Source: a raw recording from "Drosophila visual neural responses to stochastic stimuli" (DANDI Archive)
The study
The authors altered ion channel expression in single cell types of the fly motion-detection circuit to ask how the timing of excitatory and inhibitory inputs sets the speed tuning of the direction-selective cells T4 (light edges) and T5 (dark edges).

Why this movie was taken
It is one of many recordings, collected to compare T4 and T5 responses between manipulated and control flies. By its label this female is a genetic control: Tm3 driver, no manipulation. T4 and T5 neurons express GCaMP6f (brighter when calcium rises), imaged by two-photon (930 nm) in the optic lobe of a living fly. Visual stimuli were used, but what was shown during this clip, and when, is not stored. Left: fluorescence, fixed contrast. Right: dF/F against each pixel's 25th percentile in the clip, -43% (black) to +454% (white), dim pixels damped. The clip covers 0-59.69 s, the first 780 of 12762 raw frames, 4 averaged per frame (about 0.31 s, taking 13 Hz as correct; the series header says 3 Hz). Frames appear already motion-corrected, so black margins and jumps may occur; bleaching is uncorrected. Stripes or uniform flicker are probably stray stimulus light. 1 px smoothing; 2x enlargement; scale not recorded; orientation uncertain.

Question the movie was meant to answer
When and where does calcium change in T4 and T5 neurons of a control fly during a visual-stimulus session?

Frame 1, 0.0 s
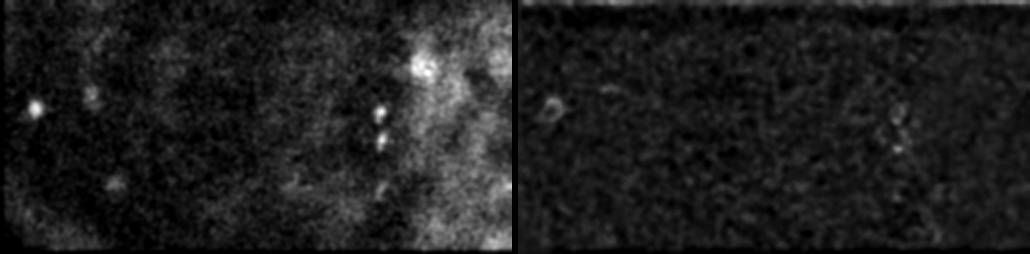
T4 and T5 neurons are the fly's first strongly direction-selective cells, known from other work to compute motion in each column of visual space. T4 dendrites in the medulla receive light-edge signals, with fast excitation from Mi1 and Tm3 and offset, differently timed input from cells such as Mi4, Mi9 and CT1. T5 dendrites in the lobula do the same for dark edges, using Tm1, Tm2, Tm4, Tm9 and CT1. Motion in the preferred direction makes these inputs coincide, so the cell depolarises and calcium enters; motion the other way lets inhibition cancel excitation. Axons of both types end in four direction-specific lobula plate layers, and their cell bodies lie together in the cortex beside the fourth layer [PMC4496578]. Altering channels in an input such as Tm3 could shift that timing and thus speed tuning; this fly carries only the Tm3 driver, so its circuit should be unaltered.

At this moment T4 and T5 appear to be near their resting calcium level. dF/F is low and grainy, with no layer or column standing out. The broad GCaMP6f-rich region, a mosaic of rounded patches, is probably the cell-body cortex, and the dimmer, faintly banded tissue beside it is probably the lobula plate. A few compact bright spots may be neurites cut crosswise. Their dF/F shows mainly thin rims, more likely slight displacement than calcium entry.

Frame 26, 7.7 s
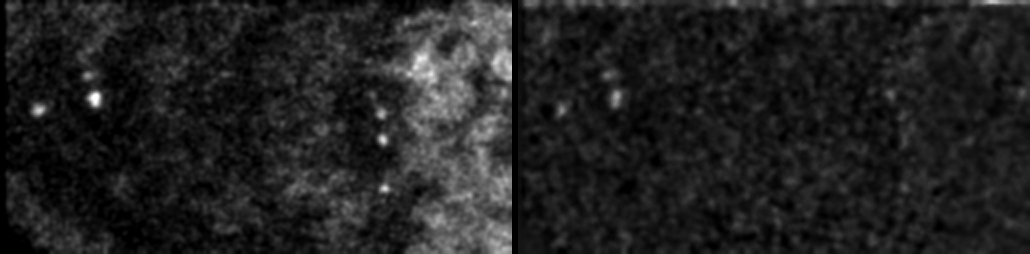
T4 and T5 show no calcium response across this stretch. dF/F in the lobula plate and in the GCaMP6f-rich region, probably the cell-body cortex, stays at its grainy floor, with no layer or patch of columns rising together. Known from other work, these cells are quiet without effective motion and respond strongly in their preferred direction, so probably no such motion has reached the eye area served by this tissue. The even background glow, which is probably stray light from the display, is steady and low for most of the interval, as expected if a dark screen were not changing.

The compact spots do change. The pair beside the cell bodies brightens in dF/F through the first seconds and again near 6.5-6.8 s, each time with a shared sideways step of about half a spot's width. By 7.7 s one distant spot has more than doubled its early brightness and another has faded from view. Such shared steps and opposite changes fit the living brain moving slightly, sideways and in depth, better than calcium entry.

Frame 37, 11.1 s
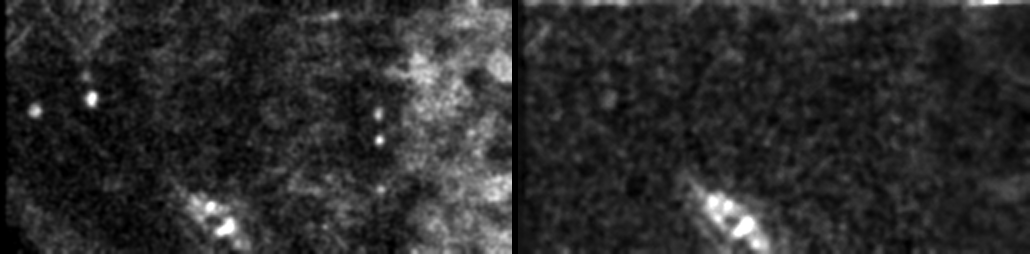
A calcium response in T4 or T5 neurites probably begins here, as a light edge starts to cross the display. The even background glow, probably stray screen light, climbs from about 8 s, and structures outside the lobula plate respond first. The curved rim and the oblique fibres beyond the distant spots brighten from 8.9 s and peak around 9.2-10.2 s, so they may be dendrites or axons whose receptive fields the edge meets early. A rounded patch among the cell bodies also rises steadily from about 10 s.

At 11.1 s an oblique cluster of bright points appears in the lobula plate, at the end nearer the rim, with dF/F near the top of the scale where only a trace was visible 0.3 s earlier. GCaMP6f is dim at low calcium, so active terminals can emerge where no outline was visible. The compact spots stay almost in place, so a shift of the whole brain is unlikely. A structure moving into the plane is not excluded; a calcium response should fade in place or continue along the layer.

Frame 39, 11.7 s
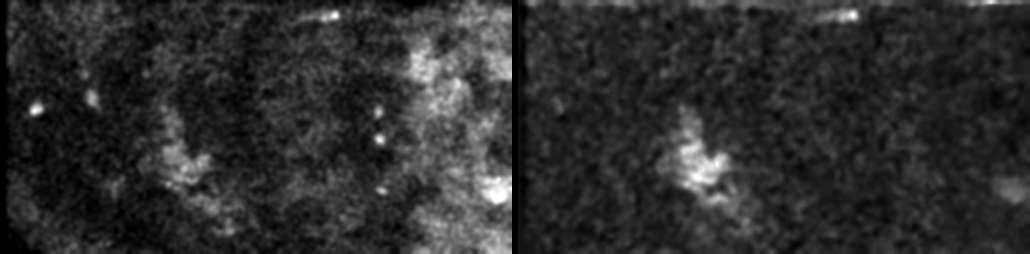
T4 or T5 terminals in neighbouring columns are now activated in sequence, as if a moving edge were crossing their receptive fields. The bright cluster extends by 11.4 s along a curved band of the lobula plate. By 11.7 s the end that was brightest first has largely faded, while the signal lies further along the same band, toward the oblique fibres. Other flies of this dataset show a similar travelling band at the same time in the session, which a chance movement of tissue would not produce.

The compact spots stay almost in place, which argues against displacement. At the first site GCaMP6f stays high for two frames and then loses about three quarters of its rise in the next 0.3 s, a half-life near 0.15 s. That is quick but within the decay rates of 1-5 per second quoted for GCaMP6 sensors at 20 °C [PMC5138832]. Because the background glow is rising, the edge was probably a light one, and T4 the likely responder.

A short streak at the tissue margin and a rounded patch among the cell bodies also brighten, perhaps other compartments or cells responding to the same stimulus. Most of the lobula plate stays quiet, as expected of spatially restricted responses.

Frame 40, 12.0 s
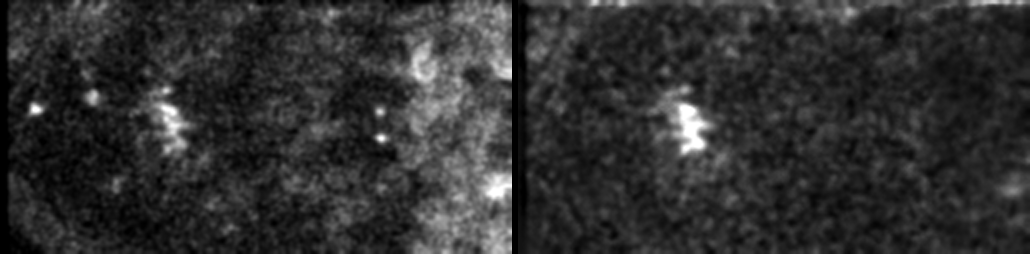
The wave of calcium in T4 or T5 terminals has moved another step along the same lobula plate band. In one 0.3 s step the broad patch gives way to a compact, jagged mass with near-saturated dF/F, lying toward the distant spots and closer to the oblique fibres. It occupies the patch's former leading end, so the newest columns are now the most active, while the columns behind have lost most of their signal.

The clearing is steep but not too fast for GCaMP6f, because the trailing sites fade at the same rate as the first site did between 11.4 and 11.7 s. The distant spots and the pair beside the cell bodies stay in place. An edge sweeping steadily over the eye would give exactly this: each column active for one or two frames, then its neighbour. The jagged outline probably follows individual terminals, each filled to a different degree.

The rounded patch among the cell bodies fades more slowly than the terminals. Somatic calcium often clears slowly because the volume is large for its surface, so this fits a cell body responding to the same stimulus.

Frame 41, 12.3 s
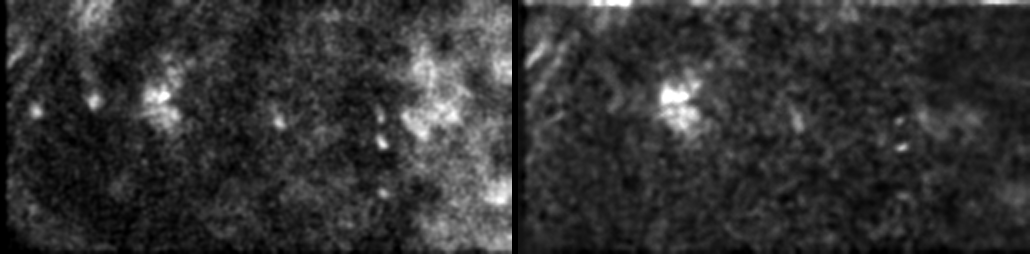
The calcium wave continues along the band of T4 or T5 terminals and now reaches the columns level with the distant spots. The active patch has moved on again by 12.3 s, with a near-saturated lobe at the site of the last frame and a dimmer lobe ahead of it, as expected when one group of columns is fading while the next fills.

Other parts of the cells join in. The oblique fibres beyond the distant spots brighten for a second time, and a new spot lights midway between the active band and the cell bodies, perhaps a terminal in another lobula plate layer at the same point of the visual map. Within the GCaMP6f-rich region a broad group of profiles next to the pair rises abruptly, by more than a third, which fits cell bodies or their neurites taking up calcium.

The spots do step slightly at this moment, by about a quarter of their width, and one distant spot dims while its neighbour persists. A little movement in depth is therefore likely and may add to the brightness of the pair, but it cannot account for a patch that advances in the same direction at every step.

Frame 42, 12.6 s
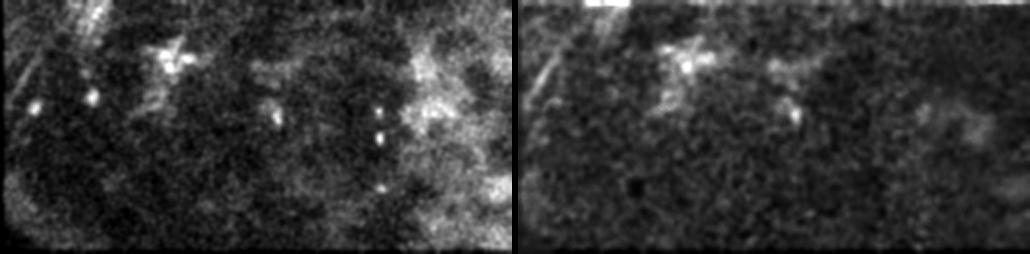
The calcium wave is still advancing through the T4 or T5 terminals, now well past the distant spots and approaching the oblique fibres. The active patch has a branched form with one intense core ahead and a fainter, broken portion behind, where columns that were near saturation 0.3 s earlier are fading. The outline changes at every step because different terminals are filled each time, while the direction of travel stays the same.

The second, weaker activity midway to the cell bodies also advances the same way: its spot brightens and a diffuse patch appears further on, level with the main patch. Two layers responding at the same point of the visual map would give this parallel progress. The fibres near the margin brighten further, which suggests that the edge is reaching their receptive fields again or that calcium is entering their axons.

The pair of spots is back at its floor, so its brief rise at 12.3 s was probably displacement. The group of profiles among the cell bodies stays about half above its resting level, now deeper inside, which is too sustained for a single-frame shift. The compact spots are almost back in place.

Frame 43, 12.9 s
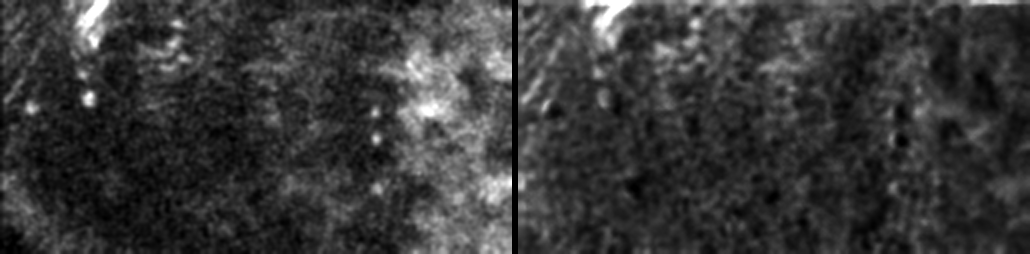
The calcium wave reaches the fibre end of the lobula plate band and begins to leave the imaged field, while the optic lobe makes a brief sideways step. The active patch breaks into a loose arc of weak points nearest the fibres, the last columns of this band in view. At the same time the fibres and the band at the tissue margin reach their brightest level, nearly four times their resting fluorescence, so neurites near the inner chiasm are probably carrying the same response.

The distant spots and the pair beside the cell bodies all step the same way by about a third of their width, leaving dark dF/F holes where they had been. Those holes mark displaced structures, not a fall in calcium. The step is far smaller than the distance the wave has covered, roughly two-thirds of the imaged length of the band in under 2 s, so movement did not create the sequence, though it may sharpen or blur parts of it.

Among the cell bodies the raised patch is fading gradually, with light and dark texture added by the step.

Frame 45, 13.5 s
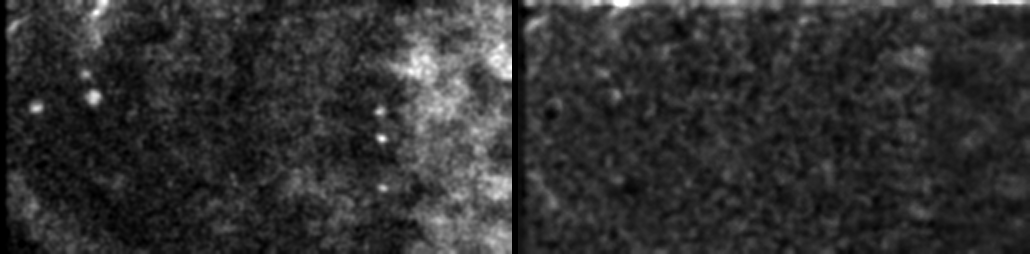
The response to the passing edge is ending, and T4 and T5 calcium returns to rest along the lobula plate band. The last weak points of the wave are almost gone by 13.2 s. The bright fibres at the margin decay over about a second, to a remnant at 13.5 s, as GCaMP6f does when calcium stops entering; a structure leaving the plane would have no reason to fade so evenly. The distant spots and the pair have stepped back, and most of the dark dF/F holes fill in, so the displacement at 12.9 s was short and separate from the longer fading.

The background glow, probably stray screen light, is now about twice its early level. If the display has become bright, the edge that crossed it was a light one, which points to T4 rather than T5. A faint, straight-edged dF/F rise beside the cell bodies is more likely this added light than a layer of active cells.

The cell-body patches fade more slowly than the terminals did.

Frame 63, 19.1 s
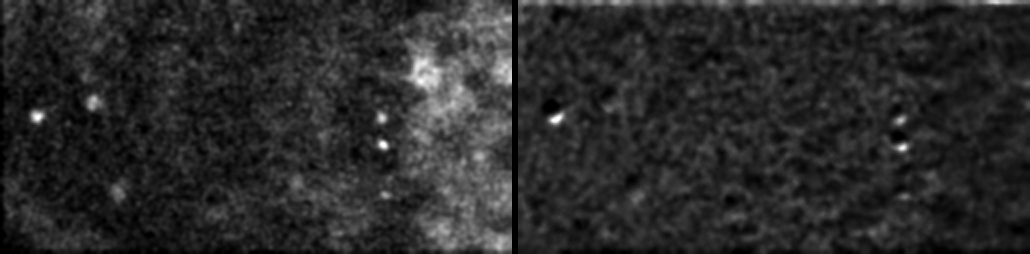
T4 and T5 terminals stay near resting calcium while the display probably remains bright. The even background glow holds its raised level to the end of this interval, yet no part of the lobula plate band responds. Known from other work, these cells signal change and motion rather than steady light, so a uniform bright screen should leave them quiet.

Among the cell bodies, one rounded patch brightens by about a third as the wave leaves the lobula plate, peaks around 14 s and fades by about 15 s, and a second patch rises weakly with it. Their round outline and slow fading fit the somata of cells that have just responded, better than terminals.

One distant spot slowly gains a bright rim from about 16 s, then by 19.1 s it and the pair beside the cell bodies step the same way, each bright on its leading side and dark behind. That is displacement, not calcium entry, and it brings no bright patch into the lobula plate. The persistent bright patch beside the pair probably reflects dense GCaMP6f filling.

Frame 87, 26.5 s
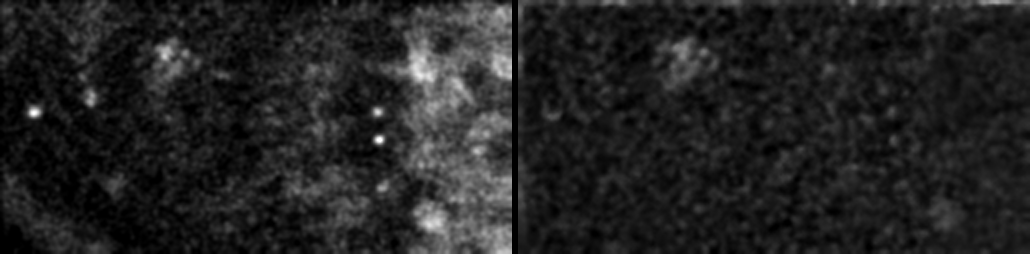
A second, weaker wave of calcium passes through the T4 or T5 terminals. From 23.1 s granular patches light at the rim end of the lobula plate, both in the outer band used at 11-13 s and in a second band closer to the cell bodies. The activity moves along both bands toward the oblique fibres, reaching mid-band at 24.0 s and the fibre end by 24.6-24.9 s. It is a repeat in the same direction along the same outer band, with roughly a sixth of the earlier summed signal there. A fringe of the response lingers at the fibre end to 26.5 s.

The background glow falls between about 20 and 26 s, so the display is probably darkening behind a dark edge, and T5 is the likelier responder. T4 and T5 terminals of the same direction preference share one lobula plate layer, which would explain why light and dark edges light the same band. The oblique fibres and rim stay dark this time, but a thin line between two distant spots brightens at 23.4 s; these may belong to T4 and T5 respectively.

A rounded patch among the cell bodies rises from about 23 s and persists, as a soma might. The compact spots shift only slightly during the wave.

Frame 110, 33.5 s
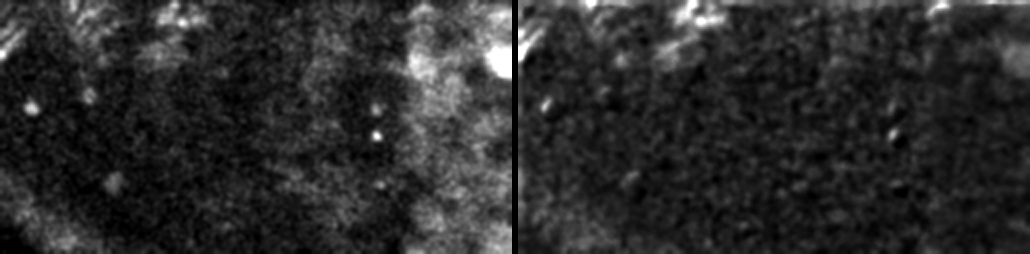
T4 and T5 return to rest after the second wave, and a third response then begins at the opposite end of the lobula plate. The terminal patch at the fibre end is almost gone by 27.1 s, and the rounded cell-body patch fades by about 29 s, more slowly. Both fade in place. The tissue is then quiet until about 32.6 s.

From 32.9 s the oblique fibres, the curved rim and a granular cluster at the fibre end brighten, and by 33.5 s the fibres are near saturation. The background glow starts to climb at about the same time, as it did before the first wave, so a light edge is probably entering the display. This time the lobula plate lights first at the end where the two earlier waves finished, which suggests motion in the other direction.

A rounded patch at the edge of the cell bodies rises by about half within 0.6 s, which fits a soma filling with calcium. The spots have stepped the same way by about a third of their width, so slight movement accompanies the onset. Earlier steps of this size, at 19.1 and 32.0 s, brought no such cluster into view, so movement alone is a poor explanation.

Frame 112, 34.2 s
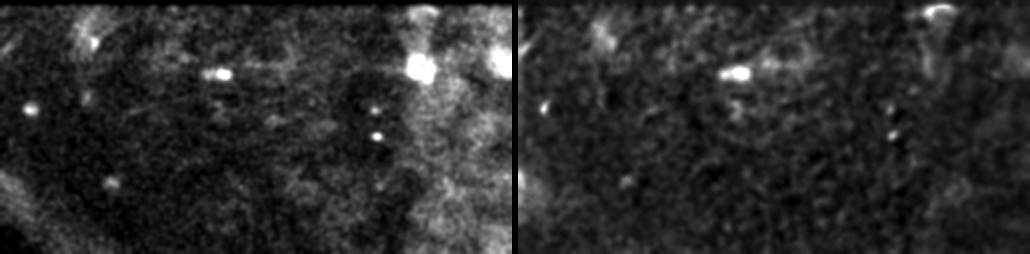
The third wave is moving along the lobula plate away from the fibre end, through T4 or T5 terminals in a layer closer to the cell bodies. The granular cluster beside the fibres weakens while a compact, tailed body lights further along from 33.8 s. By 34.2 s it is near-saturated in dF/F and has filled its tail, with fainter strands beside it, as a terminal and its branch would. It lies on the cell-body side of the band that responded at 11-13 s. Adjacent lobula plate layers prefer opposite directions [PMC5582866], so a shift of layer with the reversed order is what direction-selective cells should show.

The compact spots keep their bright leading edges, so the lobe is displaced by about a third of a spot's width, in the opposite sense to the shift between bands. Displacement therefore cannot explain the change of band.

Among the cell bodies, the patch nearest the pair rises by about a quarter to saturated fluorescence and the one at the tissue edge stays high. Their resting fluorescence is high, so a real calcium rise would give only a modest dF/F.

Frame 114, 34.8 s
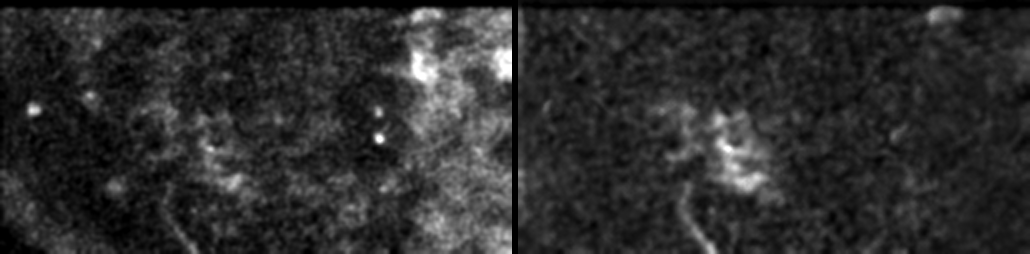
The calcium wave is now midway along the lobula plate, travelling toward the rim end. By 34.5 s the tailed body has faded and a new group of terminals is active further on: a separate spot, a cluster and a small ring around a dark centre, perhaps looping terminal branches. By 34.8 s these give way to a broader granular patch still further along, and a thin fibre on the chiasm side brightens and lengthens, possibly an axon feeding this part of the map.

Each group is active for one or two frames before its neighbour, which is how the first wave behaved, but in the reverse order. The spot beyond the main cluster lies nearer the cell bodies at the same level, so another layer is probably active in parallel.

The distant spots and the pair have nearly returned to their usual places by 34.8 s and lost most of their bright dF/F edges. The patch strengthens while the lobe is settling, so movement is not its source. The cell-body patches stay bright and fade only slowly.

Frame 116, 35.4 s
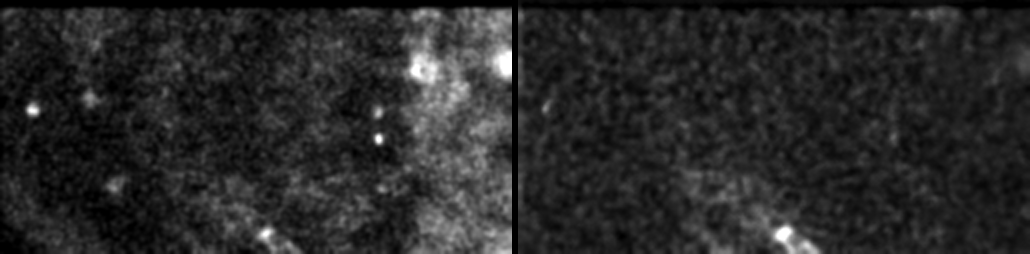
The calcium wave reaches the rim end of the lobula plate, completing a sweep opposite in direction to the one at 11-13 s. By 35.1 s the upper columns have cleared and the brightest dF/F lies in a band further along; by 35.4 s only haze remains there, and a compact, tailed body near saturation has appeared further still, at the edge of the field. Three positions reached in order within about a second are hard to get from tissue wobbling, but natural for an edge moving steadily across the eye.

The thin fibre now appears as a shorter, curved hook, probably because different stretches or neighbouring neurites are filled in successive frames. The compact spots barely move.

The active columns lie closer to the cell bodies than those of the first wave along the whole length of the band. Two adjacent layers with opposite preferences would explain this: one responding to each direction, while inhibition keeps the other mostly silent. The background glow rose during this sweep too, so T4 is again the likely responder. The cell-body patch at the tissue edge fades slowly, outlasting the terminals.

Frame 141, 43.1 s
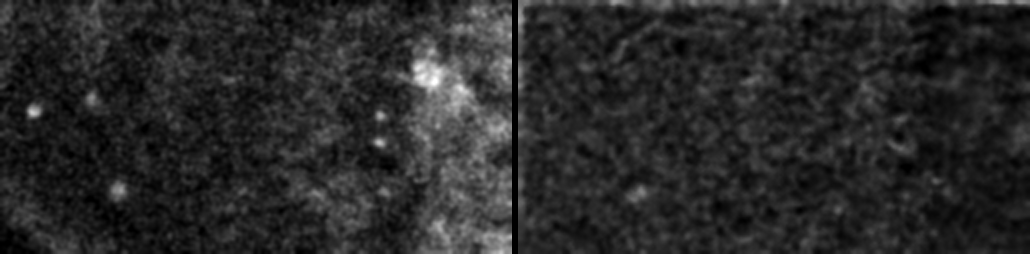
T4 and T5 terminals return to resting calcium as the wave leaves the field, and they stay quiet while the display probably remains bright. A last patch at the rim end, slightly beyond the body seen at 35.4 s, is visible at 35.7 s and gone by 36.0 s. The background glow then holds its raised level, as after the first light-edge wave, without any response in the lobula plate: steady light is not an effective stimulus.

The rounded patch at the edge of the cell-body region dims over several seconds, far more slowly than the terminals, which fits slow clearance of somatic calcium. With the compact spots almost still, profiles at the upper margin of that region brighten modestly at 37.8 s, then a short process reaching from the bright patch toward the lobula plate does so at 39.4 s; both fade by 40.6 s. They could be late calcium in a few cells, but slight depth drift could produce the same changes.

By 43.1 s the lobe has stepped slightly again: the pair dims beside dark dF/F gaps, while one distant spot brightens. These opposite changes are movement, and again no bright patch appears with them.

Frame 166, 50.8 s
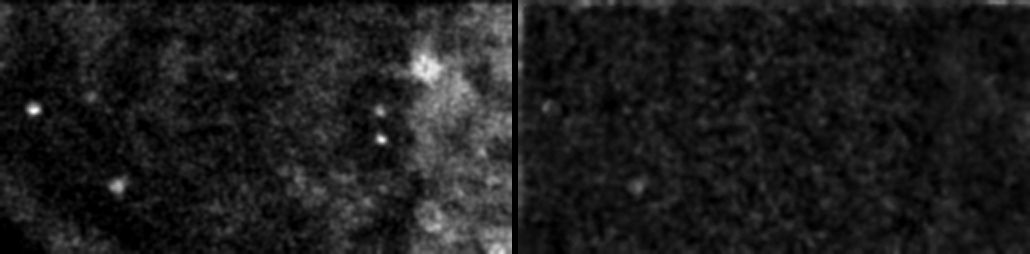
A fourth, weak wave crosses the T4 or T5 terminals before the optic lobe briefly moves. From 46.2 s faint patches light near the fibre end of the lobula plate; by 46.8 s they form a loose strip across two bands between the pair and the distant spots, and by 47.4 s the activity lies near the rim end. It follows the same direction as the wave at 33-35 s, with less than a tenth of its summed signal in the outer bands, and is gone by 48.0 s. The background glow falls between about 44 and 50 s, so this is probably a dark edge and a T5 response. A fine fibre near the distant spots lights at 47.7 s, again without the oblique fibres that brighten with light edges.

At 48.3 s, after the wave has ended, one distant spot saturates with a companion while another disappears, one of the pair is lost, and the bright cell-body patch breaks into unfamiliar texture. Such opposite changes indicate a shift in depth. It lasts one frame, and it puts no active patch into the lobula plate, which helps separate movement from calcium. At 50.8 s dF/F is at the floor.

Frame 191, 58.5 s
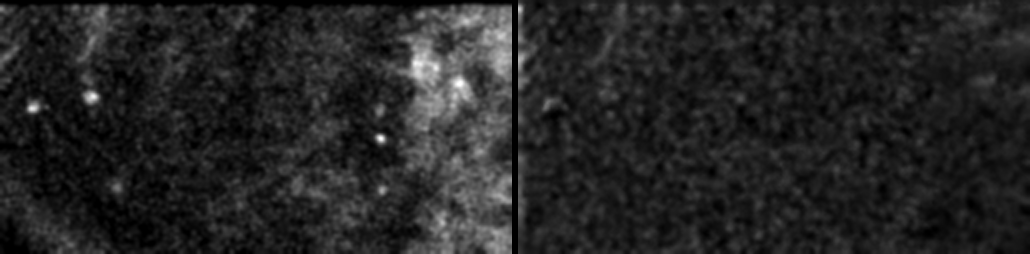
T4 and T5 terminals stay at rest for most of this interval while the optic lobe rocks slightly, and near its end an approaching stimulus probably begins to act. One distant spot brightens at 52.0-53.2 s, dims at 54.8-56.0 s and returns by 57.2 s, while another does the opposite. Such a reversible see-saw across separate structures fits depth movement better than calcium entry. Sideways steps at 53.2 and 54.5 s, with paired light and dark dF/F edges, add to this. None of it lights the lobula plate bands.

From about 56 s the background glow climbs again, as before the first and third waves. The curved rim brightens to about twice its resting level at 57.2 s, and the oblique fibres follow, peaking near 57.8 s and still visible at 58.5 s. This is the order seen at 9-10 s, so a light edge is probably entering the display, and the rim and fibres may belong to T4 cells that look at its starting side. The light-edge waves brightened these structures and the dark-edge waves did not.

A compact focus among the cell bodies brightens weakly at 58.5 s and could be an early soma response. No lobula plate band has yet responded.

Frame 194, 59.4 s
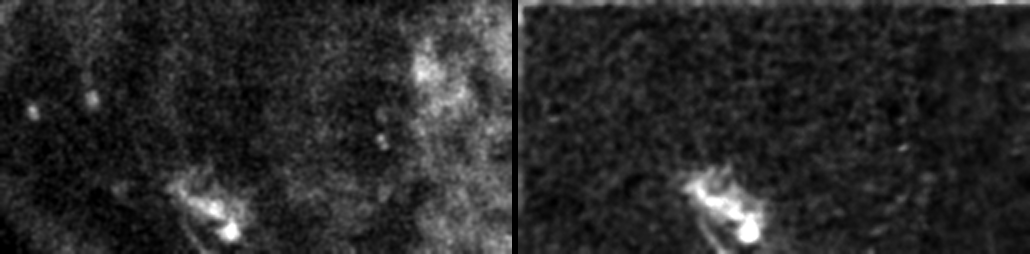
A fifth wave of calcium enters the T4 or T5 terminals, repeating the first. After the rim and oblique fibres have brightened, a near-saturated body and granular patch appear at 59.1 s at the rim end of the lobula plate, where dF/F was at the floor 0.3 s earlier. By 59.4 s the body holds its place while the patch fills into a thick band with fine branches, extending along the outer band toward the fibres.

Both frames closely resemble those at 11.1 and 11.4 s, 48 s earlier: the same place, the same shape and the same order, with the background glow again climbing. Tissue drifting through the plane would not return with such detail on such a schedule, whereas the same columns answering the same light edge would. This strongly supports a visual response, probably from T4.

By 59.4 s the distant spots dim and the pair changes shape, so the lobe moves slightly as well, but by only a small fraction of the length of the active band. The cell-body focus seen at 58.5 s has faded by 59.1 s.

